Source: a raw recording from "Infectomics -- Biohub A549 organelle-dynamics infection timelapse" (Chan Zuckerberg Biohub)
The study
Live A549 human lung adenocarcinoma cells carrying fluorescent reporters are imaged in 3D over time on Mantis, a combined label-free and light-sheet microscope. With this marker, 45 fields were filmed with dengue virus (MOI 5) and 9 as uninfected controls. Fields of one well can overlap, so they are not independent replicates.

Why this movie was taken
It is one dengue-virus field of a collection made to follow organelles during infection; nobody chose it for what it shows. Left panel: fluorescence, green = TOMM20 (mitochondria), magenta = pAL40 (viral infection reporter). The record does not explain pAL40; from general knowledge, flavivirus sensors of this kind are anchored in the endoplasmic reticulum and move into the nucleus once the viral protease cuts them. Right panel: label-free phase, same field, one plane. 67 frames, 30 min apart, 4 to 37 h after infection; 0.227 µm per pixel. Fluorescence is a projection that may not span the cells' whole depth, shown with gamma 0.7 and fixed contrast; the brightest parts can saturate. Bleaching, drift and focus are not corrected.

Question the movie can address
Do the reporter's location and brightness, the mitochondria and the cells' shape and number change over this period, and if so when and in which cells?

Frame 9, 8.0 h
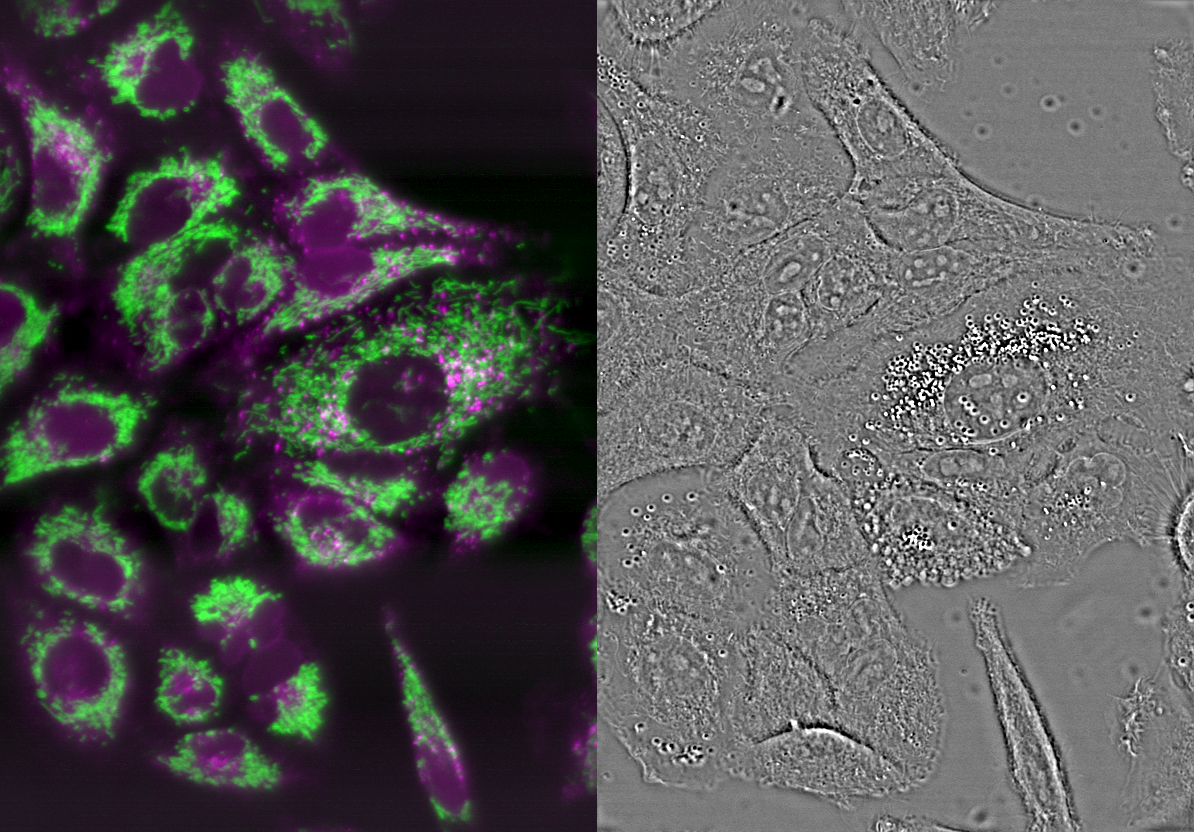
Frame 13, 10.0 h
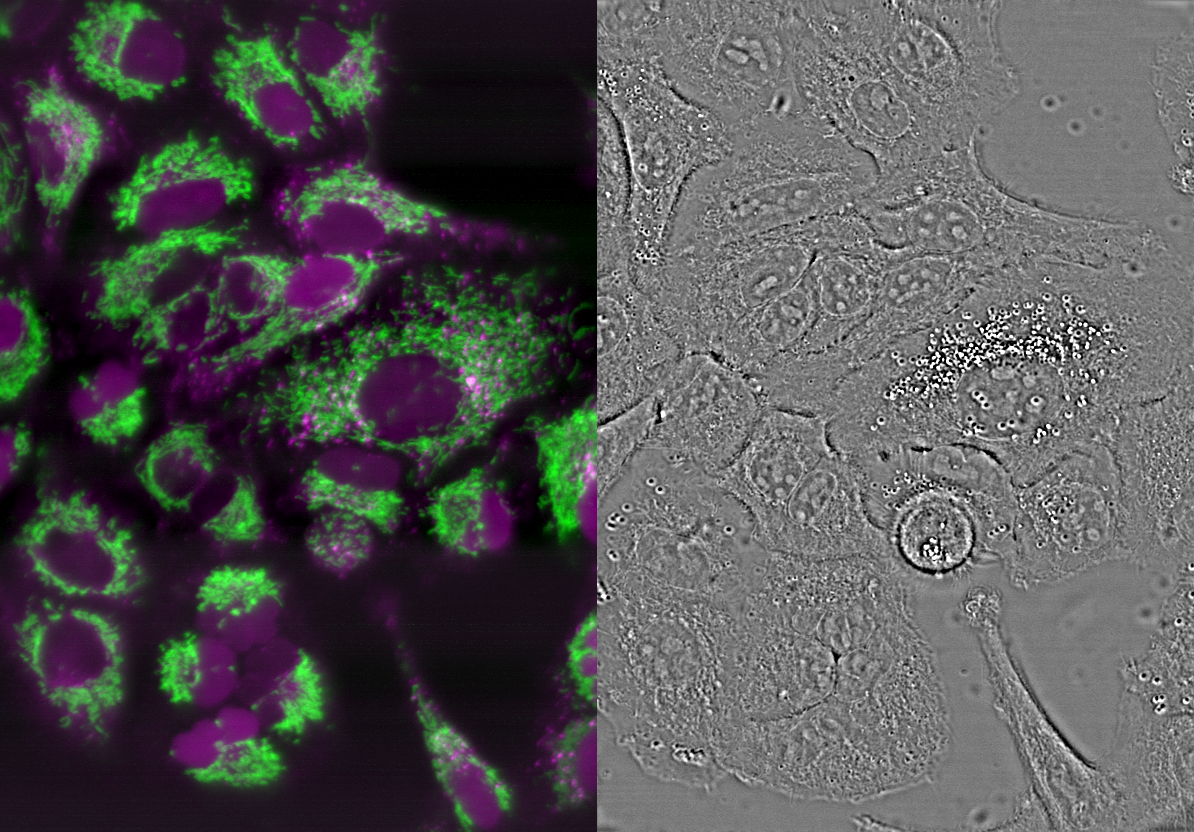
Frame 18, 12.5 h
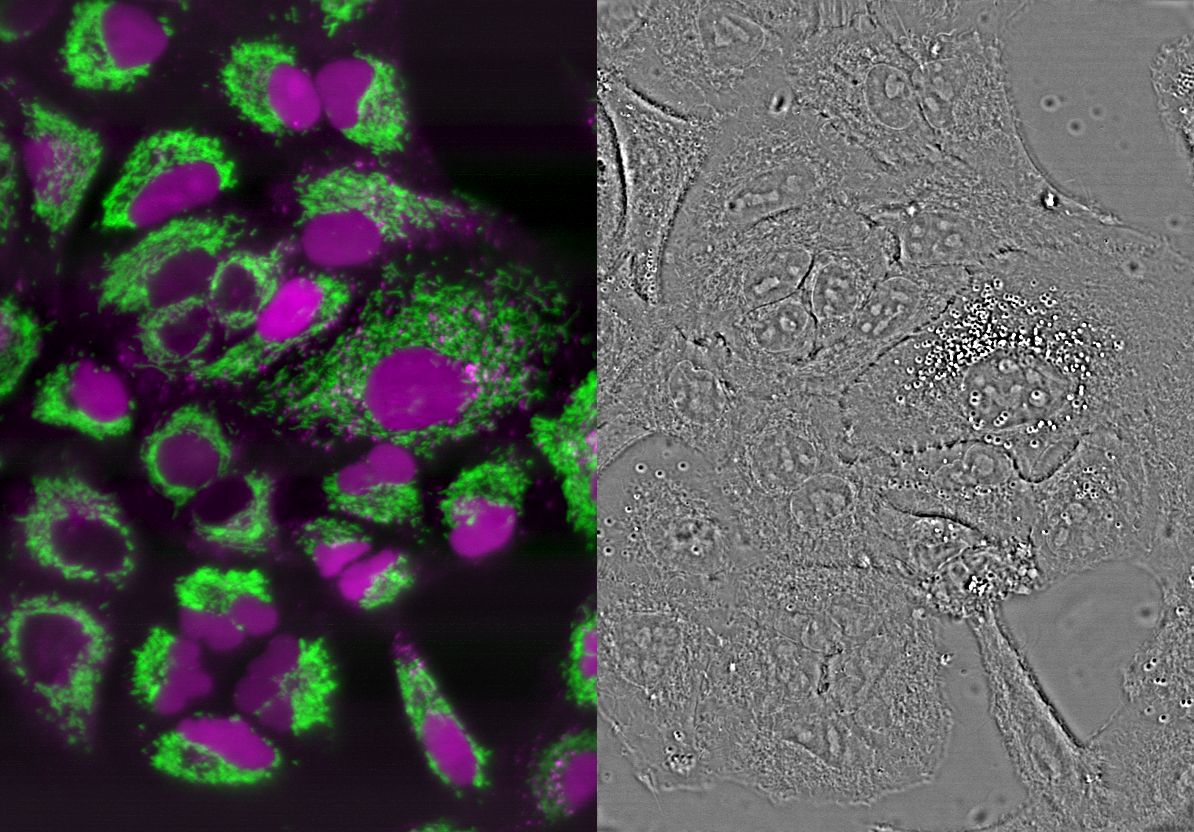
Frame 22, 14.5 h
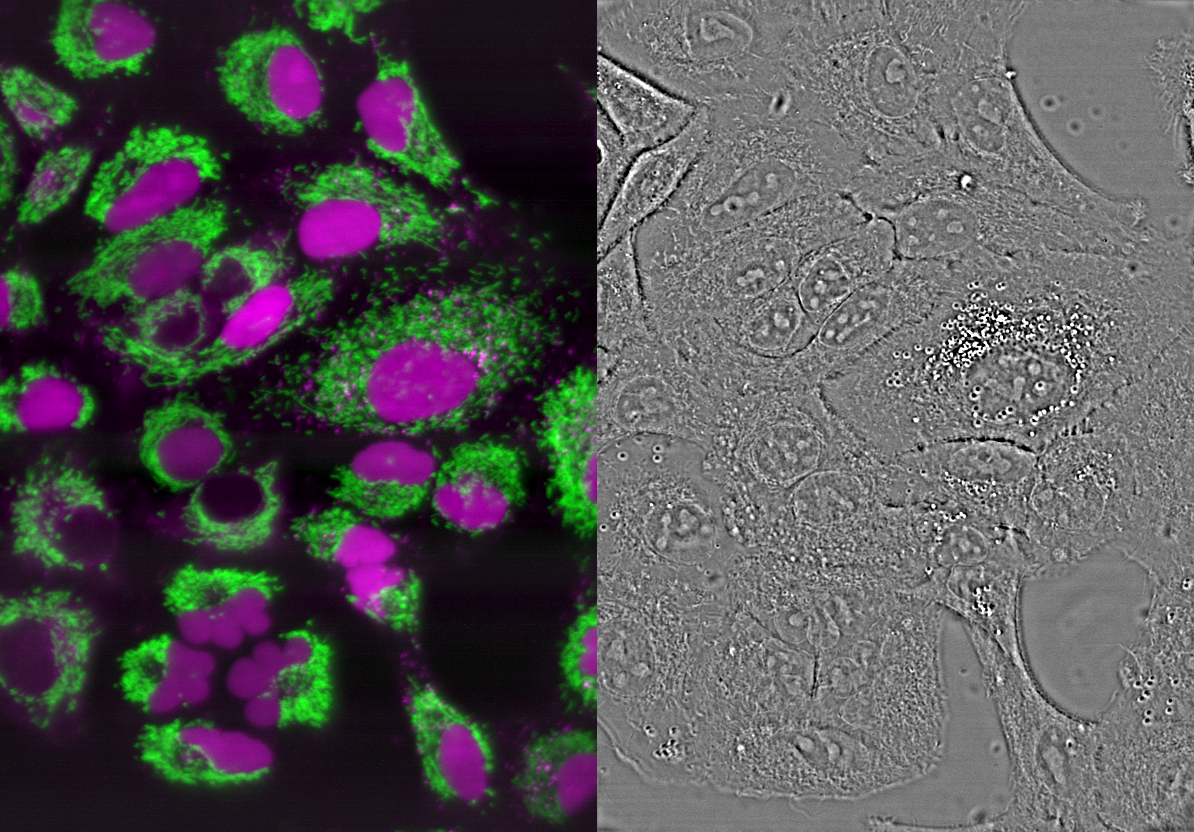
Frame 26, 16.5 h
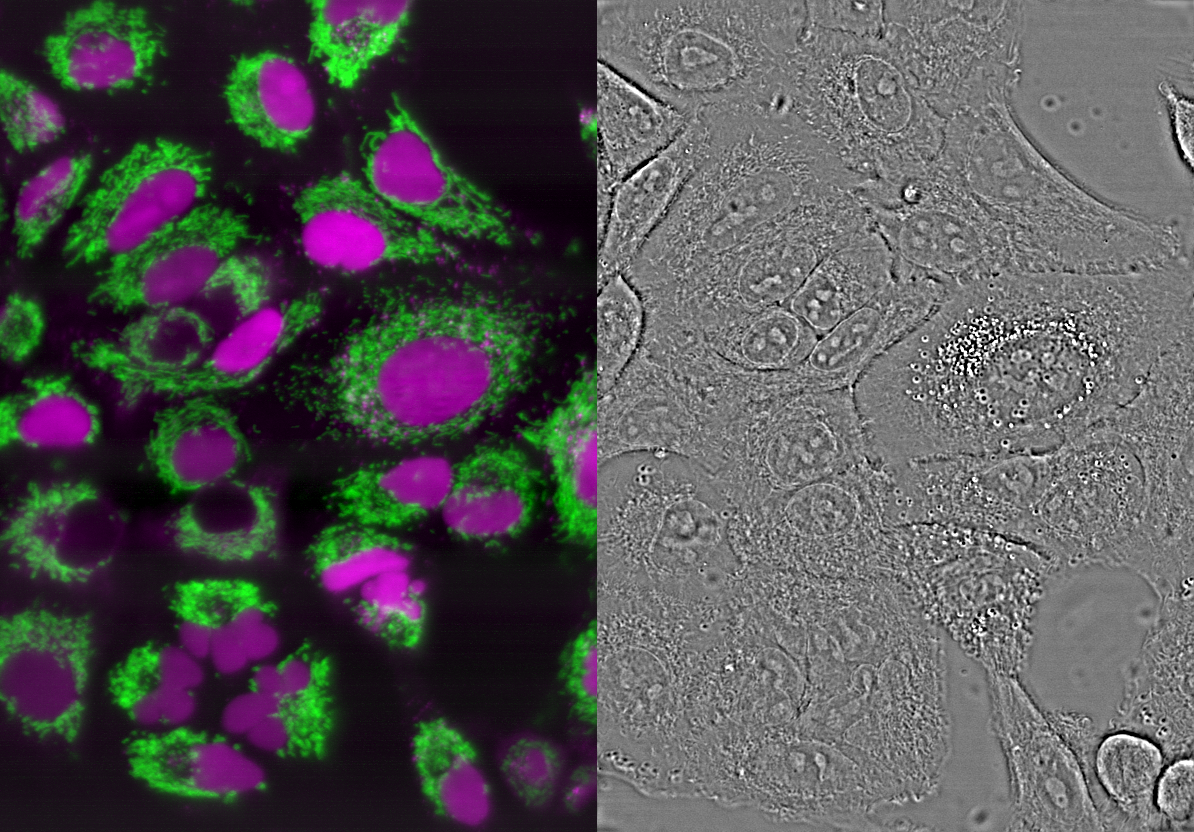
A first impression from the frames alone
Mitochondria form a one-sided cap beside many pAL40-positive nuclei but stay as a full ring around pAL40-dim nuclei. Frames: at 4 h most cells have mitochondria encircling the nucleus. From about 9.5 h the upper cells whose nuclei fill with pAL40 show a thick mitochondrial cap on one side with the nucleus pushed to the other. Dim-nucleus cells, including the two lagging sisters, the lower-left cells and the new dim daughters at 36-37 h, keep closed rings. The notes treat caps as respreading or crowding, but dim daughters also respread after division and rebuild rings. Inference: infection, or the reporter state, may accompany polarisation of mitochondria, for example by a perinuclear viral membrane zone or altered microtubule transport. Exceptions exist: the upper-left vacuolating cell and the bright left-edge cell keep mitochondria on several sides, and some lower daughters are capped before their nuclei are bright.

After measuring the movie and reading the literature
Mitochondrial caps are common without dengue too
Mitochondria often gather on one side of the nucleus in these lung cells whether or not dengue reporter fills it, and uninfected cells do it too; only a small, uncertain increase was seen as the reporter enters the nucleus.

Mitochondria in these A549 cells either surround the nucleus or gather as a crescent on one side. The first reader linked crescents to nuclei filled with the dengue reporter and rings to dim nuclei. I measured how unevenly TOMM20 surrounds each nucleus. Scoring was not blind, and cells were not outlined, so area, division time and nuclear offset remain unmatched.

The crescents are real. In the main movie median one-sidedness goes from 0.35 at 4 h to 0.54 at 13.5 h and 0.32 at 35.5 h.

The rule as written fails. One-sidedness does not correlate with nuclear reporter at any of five times, although gap size does weakly at the last (p=0.046, uncorrected). Bright and dim nuclei have medians of 0.40 (n=57) and 0.44 (n=11), and 4 of 5 dim nuclei at 13.5 h have wide gaps. Dim nuclei are few and harder to place.

Uninfected cells, where the reporter stays outside the nucleus, are often capped: a gap of at least 120 degrees in 53% of 45 cells at 13.5 h and 29% of 48 at 28.5 h. Caps are also present at 4 h in all three infected wells opened. Two main-movie cells, P and T, were strongly capped before the reporter entered and nearly symmetric once their nuclei were very bright, although T peaked just after entry.

The within-cell test does not fully close the case. Across reporter entry, one-sidedness rose in 8 of 12 tracked infected cells (mean +0.10) and in 11-12 of 26 uninfected ones (mean -0.01), p=0.048. I chose this bracket after an earlier one showed no difference (7 of 12, p=0.26). Main bright cells at 13.5 h also exceeded uninfected cells (p=0.035), but not without the lower cluster (p=0.30). Cells share fields and all controls share one well, so these p values are optimistic.

A partial-depth projection could exaggerate caps by missing mitochondria above or below the nucleus, in both conditions; this cannot be checked here. Bleaching cannot darken one side, and it was similar in all fields.

The record has no paper. The nearest result is dense one-sided mitochondrial condensation in West Nile virus-infected A549 cells by 30 h. What is seen here is that caps are common with and without infection. A small transient increase with dengue is possible but unproven. Its mechanism, and the ordinary causes I infer for caps, were not tested.

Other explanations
1) Infection adds a small, transient one-sidedness around reporter entry (replication zone or aggresome at the centrosome): about 30%. For: 8 of 12 tracked cells rise versus 11-12 of 26 uninfected, p=0.048; main median peaks at frame 20. Against: bracket chosen post hoc; hand-placed ellipses; cells of one field not independent; all controls from one well; no dose relation; 4 of 12 cells do not rise; level after entry not clearly above uninfected (p=0.09). Mechanism untested: no replication, ER or centrosome marker. Reporter may lag replication.
2) Projection: a partial-depth projection could hide mitochondria above or below the nucleus and exaggerate caps. It affects both conditions, but cells that round or flatten differently with infection could bias the comparison. About 5% as the sole cause; not testable without stacks.
3) Bleaching: TOMM20 falls similarly in all five fields; thresholds are per cell, and dipole is a ratio. It cannot darken one side. Rejected as the cause.
4) Placement bias: dark nuclei are placed less accurately than bright ones, so dim cells may score falsely one-sided. Jitter of 4 px had little effect, but systematic error is not excluded.

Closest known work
Nearest: PMC13288479 (opened, passages): in WNV-infected A549 cells mitochondria are broad in mock and at 16 hpi, and most condense with replication vesicles on one side of the nucleus by 30 hpi; WNV and ZIKV vesicles collect at the centrosome. Same: cell line, one-sided mitochondria. Differs: WNV for mitochondria, MitoTracker with fixation, late dense condensation; here caps exist from 4 h and in uninfected cells, and one-sidedness is lower at 35 h. Left as new, if real: only a small transient rise with dengue.
PMC10754076 (opened, passages): ZIKV concentrates ER in perinuclear compartments; passages read do not measure mitochondria.
PMC9640912 (opened, passages): dengue protease reporter entering the nucleus with perinuclear ER increase; mitochondria only as a future extension.
PMC10766649 (opened, passages): ZIKV moves cytoskeleton to the perinuclear region; no mitochondria in the passages read.
PMC12005442 (opened): searched words gave no match. PMC12469820: abstract opening only.

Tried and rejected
Automatic segmentation of bright nuclei in 3 infected wells, up to six frames each: rho from -0.40 to 0.86, significant only in main frame 20 (n=7); neighbouring dim nuclei were not partitioned, so not relied on. First tracking bracket reported beside the second. Not done: blind scoring, area and division matching, centroid offset. Not opened: A_2_000000, A_2_002002, B_2_002001, A_4_001001. Novelty is scored for the rule as written (caps with bright nuclei, rings with dim); the small transient rise is left open.

